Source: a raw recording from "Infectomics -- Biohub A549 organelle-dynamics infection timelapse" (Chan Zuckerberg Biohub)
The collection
Live human lung adenocarcinoma A549 cells carrying fluorescent reporters are filmed on Mantis, a combined label-free and light-sheet microscope, to follow organelle dynamics during infection. With this marker, 81 fields were filmed in each of three wells: uninfected (B2, no virus or vehicle), dengue virus at MOI 5 (B3) and Zika virus at MOI 5 (B4).

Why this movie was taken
It is one dengue-well field, not chosen for what it shows. Left: fluorescence, green = CAAX-mScarlet (plasma membrane), magenta = H2B-IFP (nucleus). Right: label-free phase of the same field, one plane. There are 11 frames, 120 min apart, from 5 to 25 h after infection, taking the archive's 'hours post perturbation' as the first frame; 0.260 µm per pixel. Nothing reports which cells are infected. The fluorescence projection may not span the cells' whole depth; it is shown at gamma 0.7 with fixed contrast, and bright parts can saturate. Bleaching, drift and focus are uncorrected. Machine-predicted channels are not shown. Fields of one well can overlap, so they are not independent replicates.

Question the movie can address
What, if anything, changes in cell shape, plasma membrane, nuclei, cell number or phase texture over these hours, and does it differ from the uninfected and Zika wells?

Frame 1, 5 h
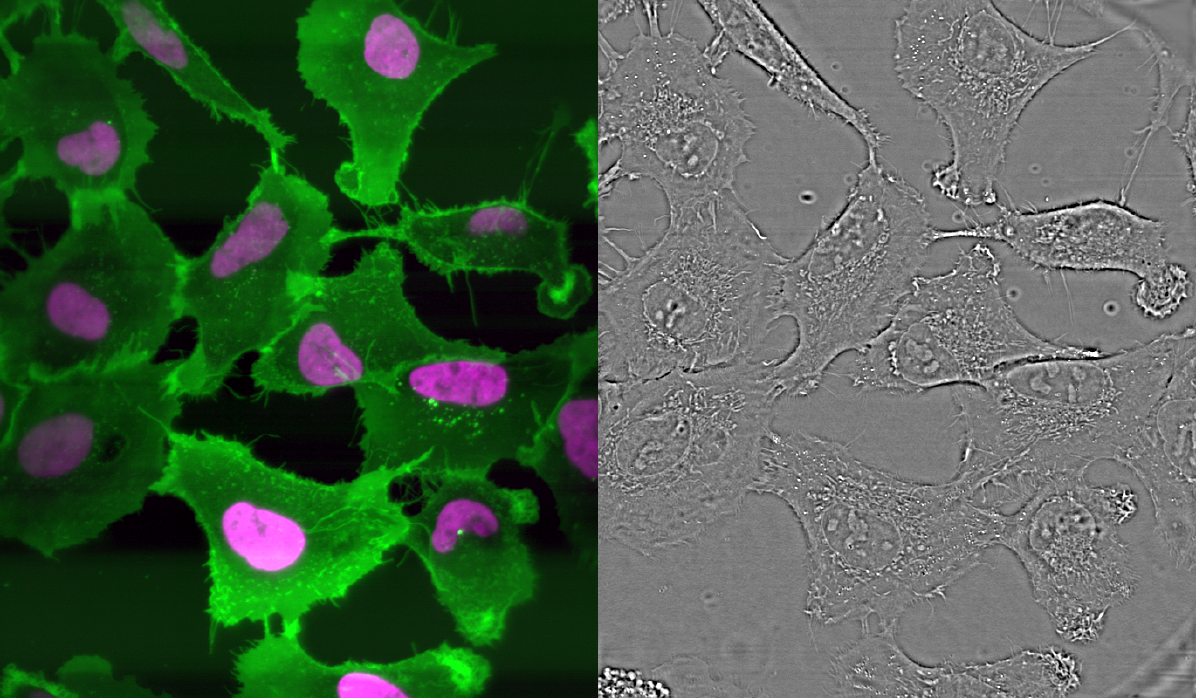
These are A549 lung carcinoma cells, an epithelial line that spreads on its substrate, crawls, touches neighbours and divides. CAAX-mScarlet is held by a lipid anchor on the inner face of the plasma membrane, so it traces edges, protrusions and some internal membranes that exchange with the surface; H2B-IFP marks chromatin. Dengue virus is known to enter by endocytosis and copy its RNA on remodelled ER, so its factories would lie in cytoplasm that neither reporter labels. The experiment asks whether infection eventually alters shape, adhesion, nuclei or survival.

At 5 h, probably before much new virus is released, the cells look healthy and motile. About a dozen well-spread cells form a loose, subconfluent sheet, joined by thin bridges and fringed with filopodia or retraction fibres. Several push out curled, CAAX-rich ruffles that are also rough in phase, suggesting active actin-driven protrusion. The nuclei are in interphase, with nucleoli clear in phase and no condensed chromosomes. Fine granules and threads around them are probably vesicles and mitochondria. One cell carries CAAX puncta beside its nucleus, and another a single spot in the notch of a kidney-shaped nucleus, probably endosomal or recycling membranes. Such features also occur without infection, so nothing here identifies an infected cell.

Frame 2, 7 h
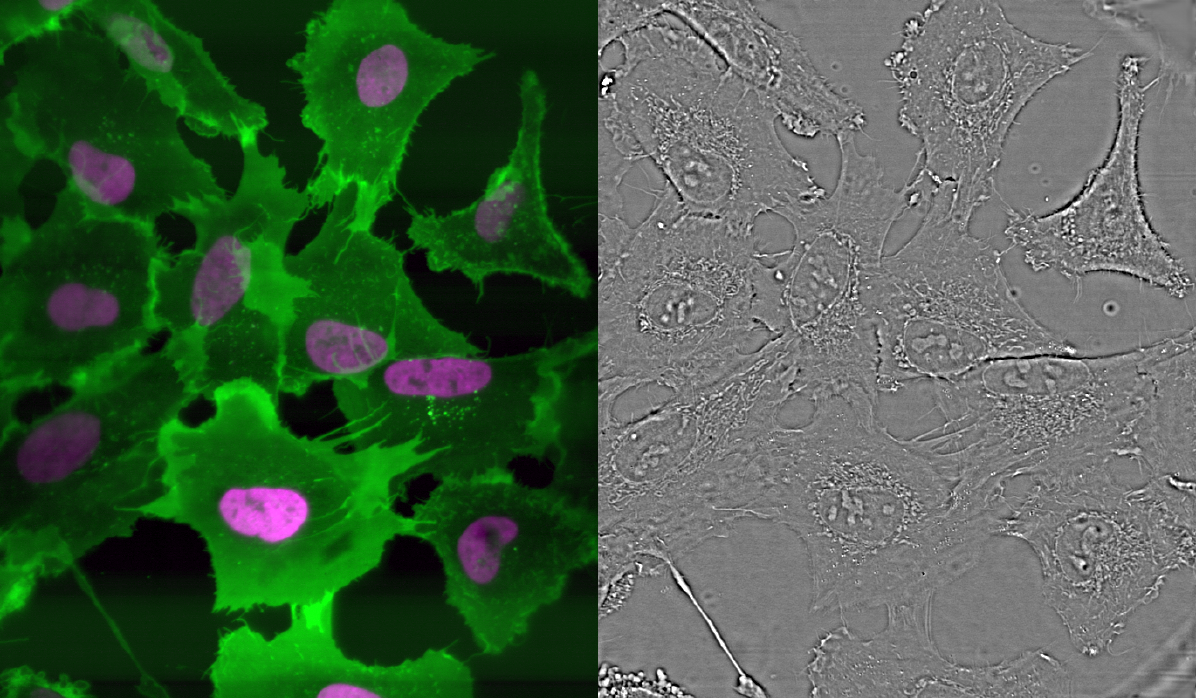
The cells are spreading and rebuilding contacts, closing parts of the loose sheet without dividing or dying. The cell with the strongest CAAX signal pushes a broad lamella into the gap above it and sends spikes across its right-hand neighbour. Its surface also loses most of the short CAAX-rich ridges and dots seen at 5 h. Flattening probably draws such membrane folds into the growing lamella, and its granules now ring the nucleus with a smoother periphery in phase. The central cell likewise fans out toward its upper neighbours.

Contacts are lost too: the cell at the right gives up the thin bridge that ran to the central cell's left neighbour, and its curled ruffle, and becomes triangular with one long arm, as in repolarisation for crawling.

The perinuclear CAAX puncta persist in one cell, consistent with a stable endosomal pool, while the spot at the notched nucleus fades to a faint dot beside the notch. Nuclei remain in interphase with clear nucleoli. All this fits ordinary A549 motility; no infection effect can be singled out.

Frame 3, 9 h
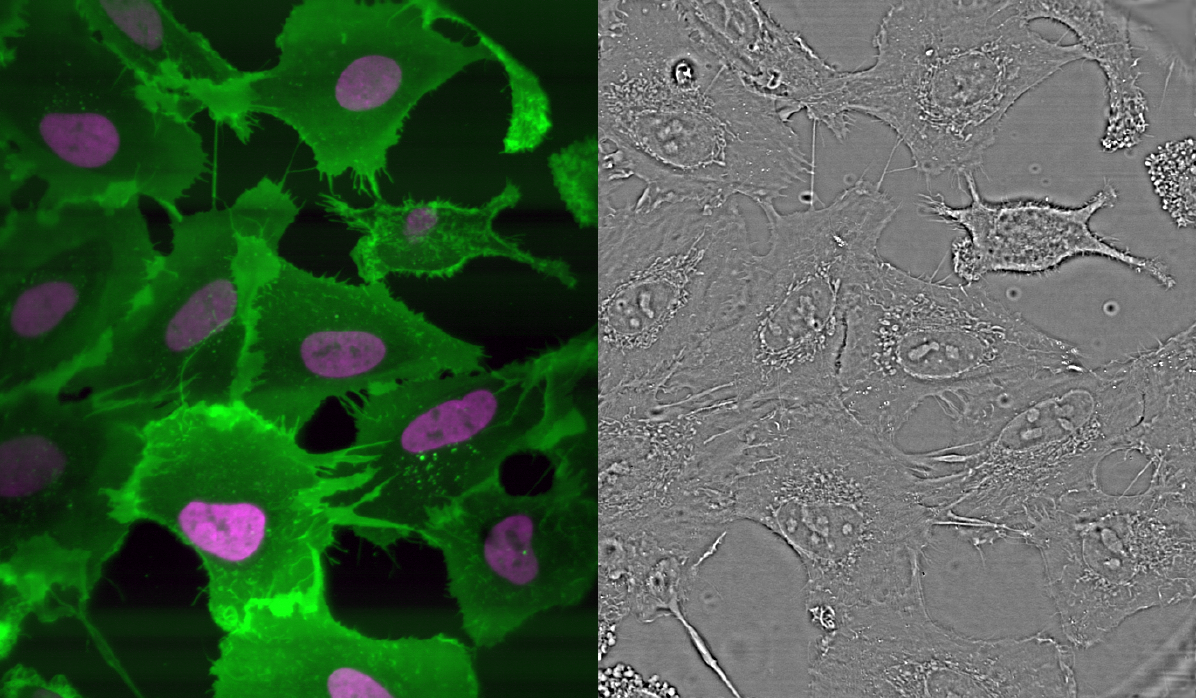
The cells keep trading contacts, and the strongest CAAX cell now polarises. Its front broadens into a fan with a ruffled, spiky edge, while its body narrows behind and the nucleus sits toward the rear, as in a crawling cell. The front gains no clear ground, perhaps because neighbours block it. Short CAAX ridges return to its surface, so the smoothing seen at 7 h was temporary. The cell below now meets it along a CAAX-rich border, probably ruffled or overlapping membranes.

The upper cell joins its left neighbour and pulls away from the central group, leaving thin strands, probably retraction fibres or tethers.

The triangular cell withdraws its long arm, shifts toward the group and contracts into a compact body with several short processes. Its H2B area looks smaller, but the projection may miss part of a thickened cell, so this does not establish nuclear shrinkage. A rounded, granular cell enters at the right edge; its state is unclear.

The perinuclear puncta persist. Other visible nuclei remain in interphase, and no change can be assigned to dengue.

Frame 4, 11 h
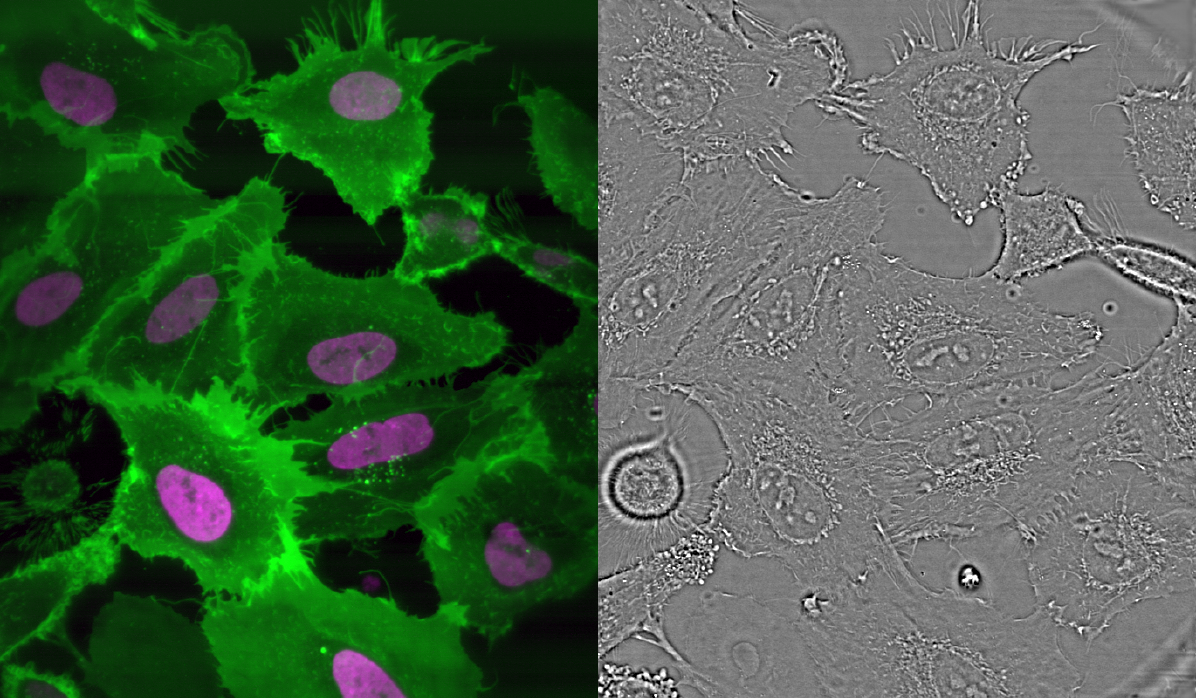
A cell at the left edge lets go of most of its adhesions and rounds up, the largest state change so far. Phase shows a smooth, refractile sphere, and CAAX traces a dense halo of fibres around its dim body, probably retraction fibres still anchoring it. This favours mitotic rounding, since fringed, rounded cells in the uninfected wells can hold condensed chromosomes. Here no chromatin is resolved, perhaps because it lies above the projection, so detachment or early death remains possible.

The strongest CAAX cell abandons its fan: it sends spiky, membrane-rich lamellae over its right-hand neighbours, and its nucleus turns and elongates, as when the cytoskeleton realigns. The upper cell retracts its far edge, leaving combed fibres, and tapers toward the formerly triangular cell. That cell is smaller, and its H2B now shows as two dim patches, from a lobed nucleus or two nuclei. It also touches a slender cell with its own H2B signal, either a newcomer or a sister from an unseen division.

CAAX puncta now flank both sides of their nucleus, suggesting endosomal redistribution. A small H2B-positive body in a gap may be a dead-cell fragment. None of this is specific to dengue.

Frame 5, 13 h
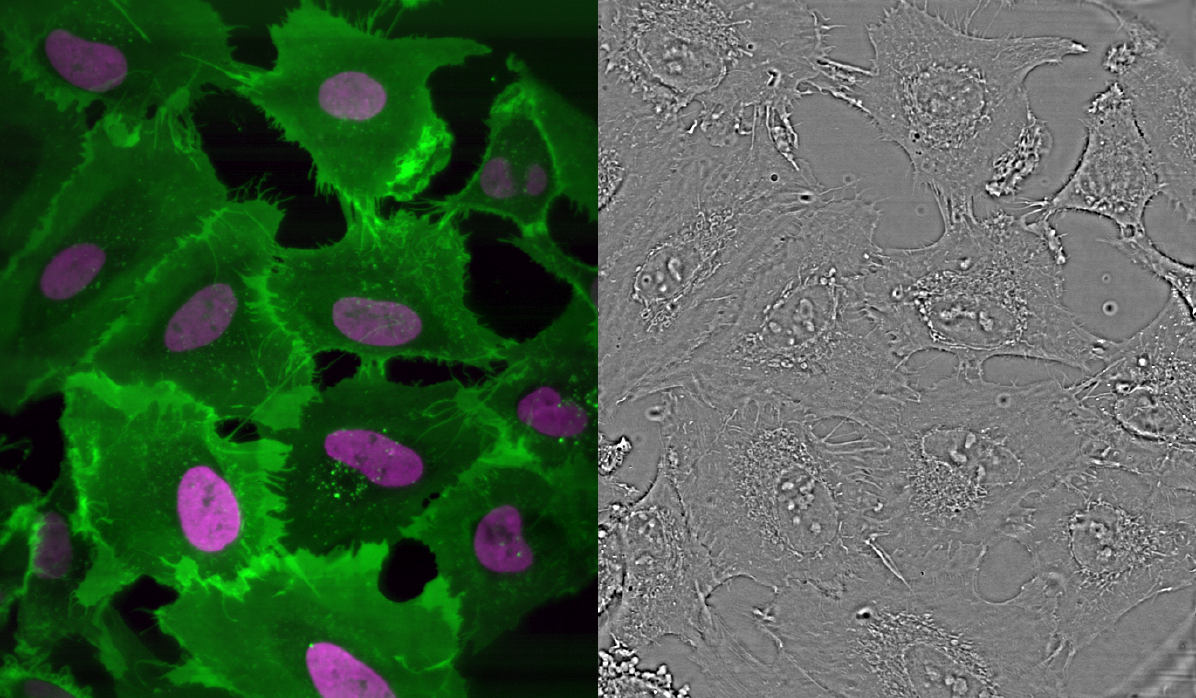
The sheet tightens through respreading and membrane turnover. The strongest CAAX cell spreads into part of the space left of it, replaces its spiky right-hand overlap with flatter, scalloped lamellae, and turns its nucleus upright. The rounded cell and its halo of fibres are gone. A spread cell with a dim H2B nucleus now lies nearby, possibly that cell or a daughter, but the two-hour gap hides the link, so mitosis remains unproven.

The upper cell loses most of its far-edge fibres, raises a curled, CAAX-rich ruffle that is rough in phase, and ties itself to the central cell by short strands. Beyond it, the compact cell respreads, and the two H2B patches already present at 11 h sharpen into two lobes separated by a clear gap within one outline. This could be a deeply folded nucleus, a binucleate cell or two overlapping cells. The slender cell still hangs from its lower end, so these lobes are not that pair.

The CAAX puncta gather on one side of their rotated nucleus among phase-dense granules, consistent with microtubule-based clustering of endosomes. The H2B-positive fragment has left its shrinking gap. No clear cytopathic change appears.

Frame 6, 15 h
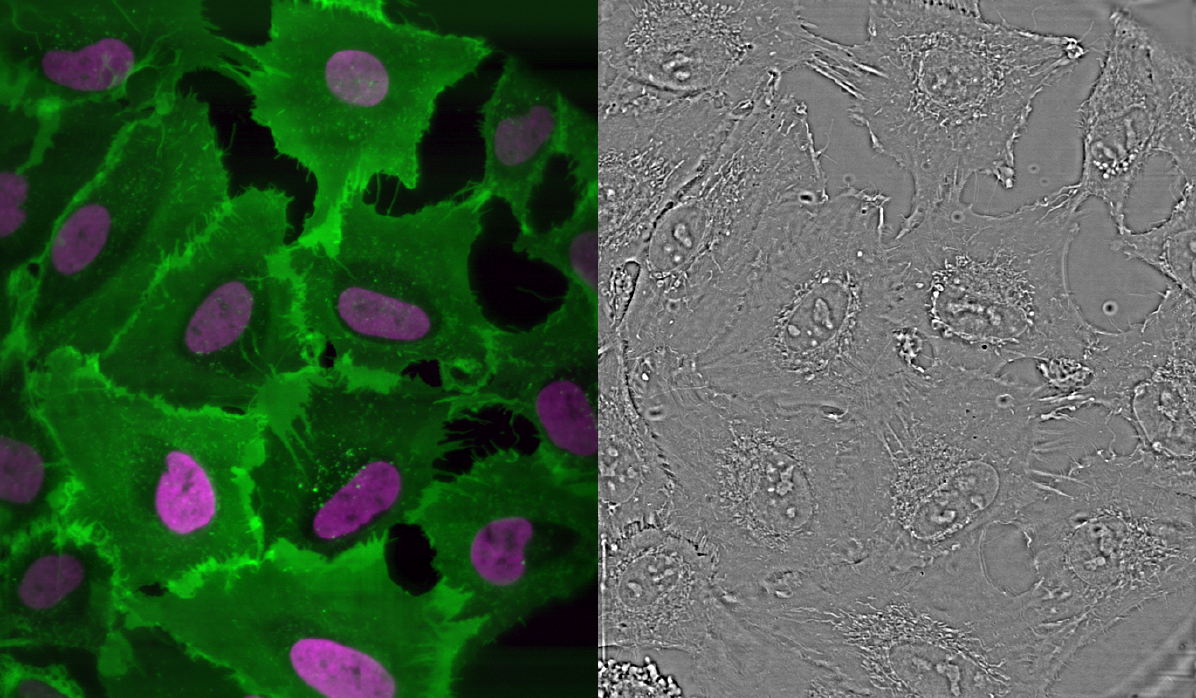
The sheet keeps remodelling its borders. The upper cell flattens its curled ruffle and extends a CAAX-rich tongue into the junction between the central cell and its left neighbour, so its protrusive activity has probably moved from a free edge to a contact. That left neighbour appears to send a spiky lamella over the punctate cell, while the strongest CAAX cell pulls back its scalloped overlap. On the punctate cell's right side a contact opens, leaving comb-like retraction fibres.

Two small, curled CAAX patches, rough in phase, form beneath the central cell, probably local ruffles, though adhering debris is possible.

The punctate cell's nucleus swings to the opposite tilt and its puncta scatter along the upper side, so this pool moves but persists. The two-lobed H2B signal now reads as one indented nucleus, favouring a lobed nucleus over a binucleate cell. More nuclei appear at the left edge, from migration or an unseen division. Nucleoli remain clear, and nothing points to dengue damage.

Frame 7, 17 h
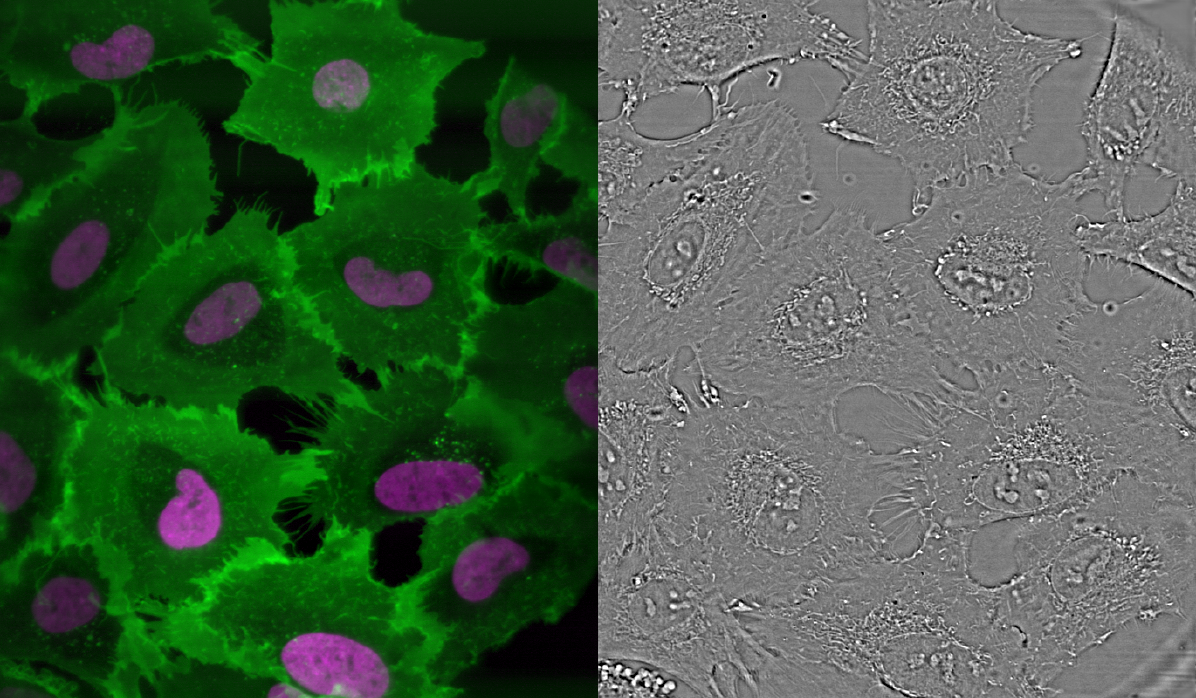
The punctate cell crawls to the right and closes the gap it had there. Its trailing side peels from both left neighbours, opening new gaps crossed by comb-like retraction fibres, whose adhesions probably release more slowly than the membrane between them. Its nucleus swings level and its CAAX puncta regroup above it over phase-dense granules, consistent with endosomes tracking a repositioned microtubule centre. The neighbour's spiky lamella over this cell has largely withdrawn.

The upper cell pulls its CAAX-rich tongue out of the junction, so that invasion was temporary. Both curled patches beneath the central cell are gone, favouring ruffles, though adhering debris could have washed away.

The central cell's nucleus bends into a kidney shape and the strongest CAAX cell's notch deepens. Flavivirus replication compartments are known to gather beside the nucleus [PMC10754076, Zika], where they could press on it, but cytoskeletal forces bend nuclei too: notched nuclei were present here at 5 h and also occur in the uninfected well. Without an infection marker, this is only worth following; no cell visibly dies or divides.

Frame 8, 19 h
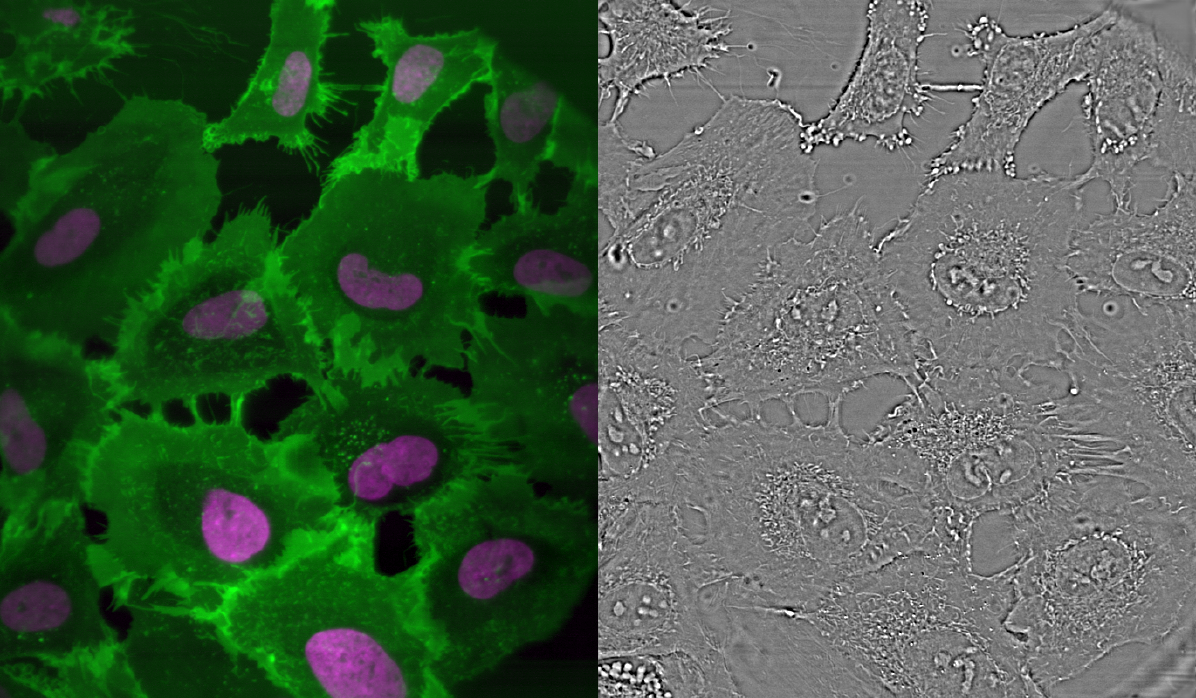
The upper cell has divided, the best evidence for proliferation so far. Where it was spread around one interphase nucleus at 17 h, two smaller, CAAX-bright cells stand apart, each with an intact nucleus of similar H2B signal. A straight strand about 17 µm long joins them and carries a small phase-dense node, as expected of a late cytokinetic bridge with its midbody rather than a plain retraction fibre. Their beaded edges in phase suggest blebbing during respreading. Rounding and chromosome separation fell between frames. This cell could therefore still complete mitosis in the dengue well, though its infection status is unknown.

The strongest CAAX cell's nucleus loses its notch and becomes egg-shaped, which favours passing cytoskeletal force over a lasting factory indentation there; the central cell's stays kidney-shaped. The punctate cell reverses leftward, closing its gap with the strongest CAAX cell and trailing retraction fibres on its right. Its H2B now appears two-lobed, perhaps a nucleus folded by this turn, while its puncta persist. No cell visibly dies.

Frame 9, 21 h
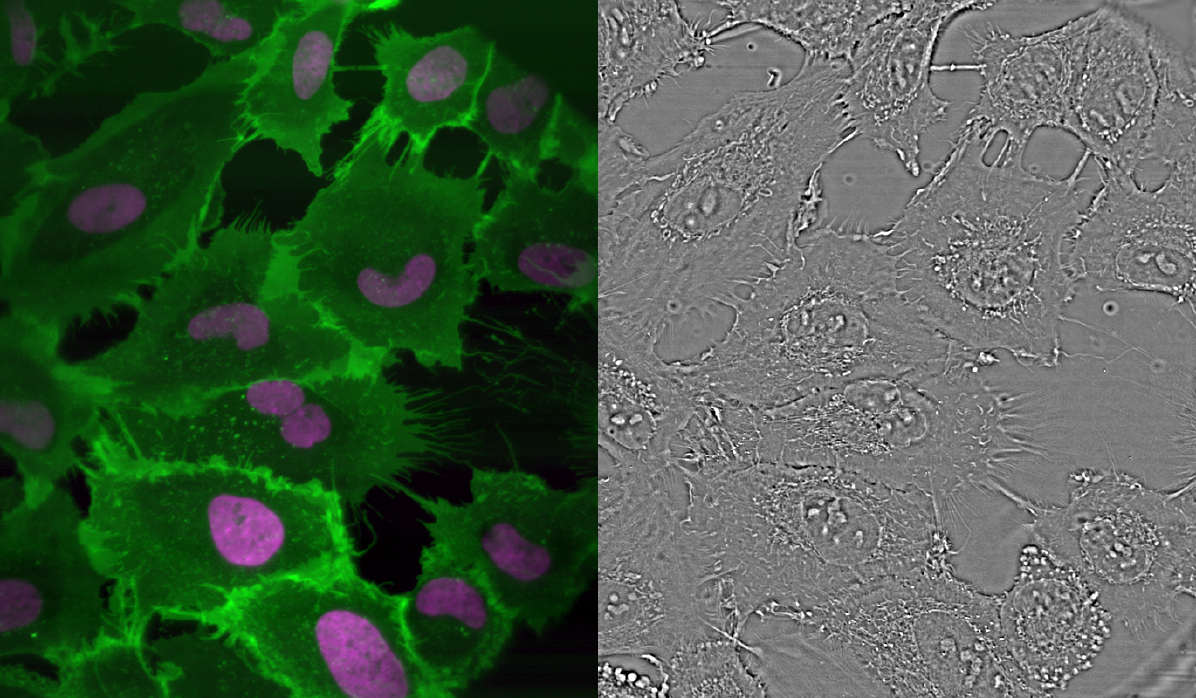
A second division may have occurred at the lower right, though the evidence is weaker. The cell that was spread around one interphase nucleus at 19 h gives way to two smaller cells with separate, indented nuclei, of about 160 µm² each where the single nucleus covered 220 µm². Only one has a beaded, blebbing edge in phase and no bridge joins them, so a newcomer remains possible. The upper pair is still tethered by its strand, now about 14 µm long with its midbody-like node, but has spread with smoother edges, as expected of daughters that enter interphase before abscission.

The punctate cell continues leftward, driving between its left neighbours and leaving a fan of retraction fibres. Its two H2B lobes now meet only at a narrow waist, so one deeply constricted nucleus or two touching nuclei are both possible. Its puncta spread out on the leading side. The right-edge cell has withdrawn from view, opening a wide gap crossed by fibres.

The central cell's nucleus curves more deeply and its left neighbour's bends too. Juxtanuclear viral factories could contribute, but migration forces could also do this, and the strongest CAAX cell's nucleus stays rounded. No death is visible.

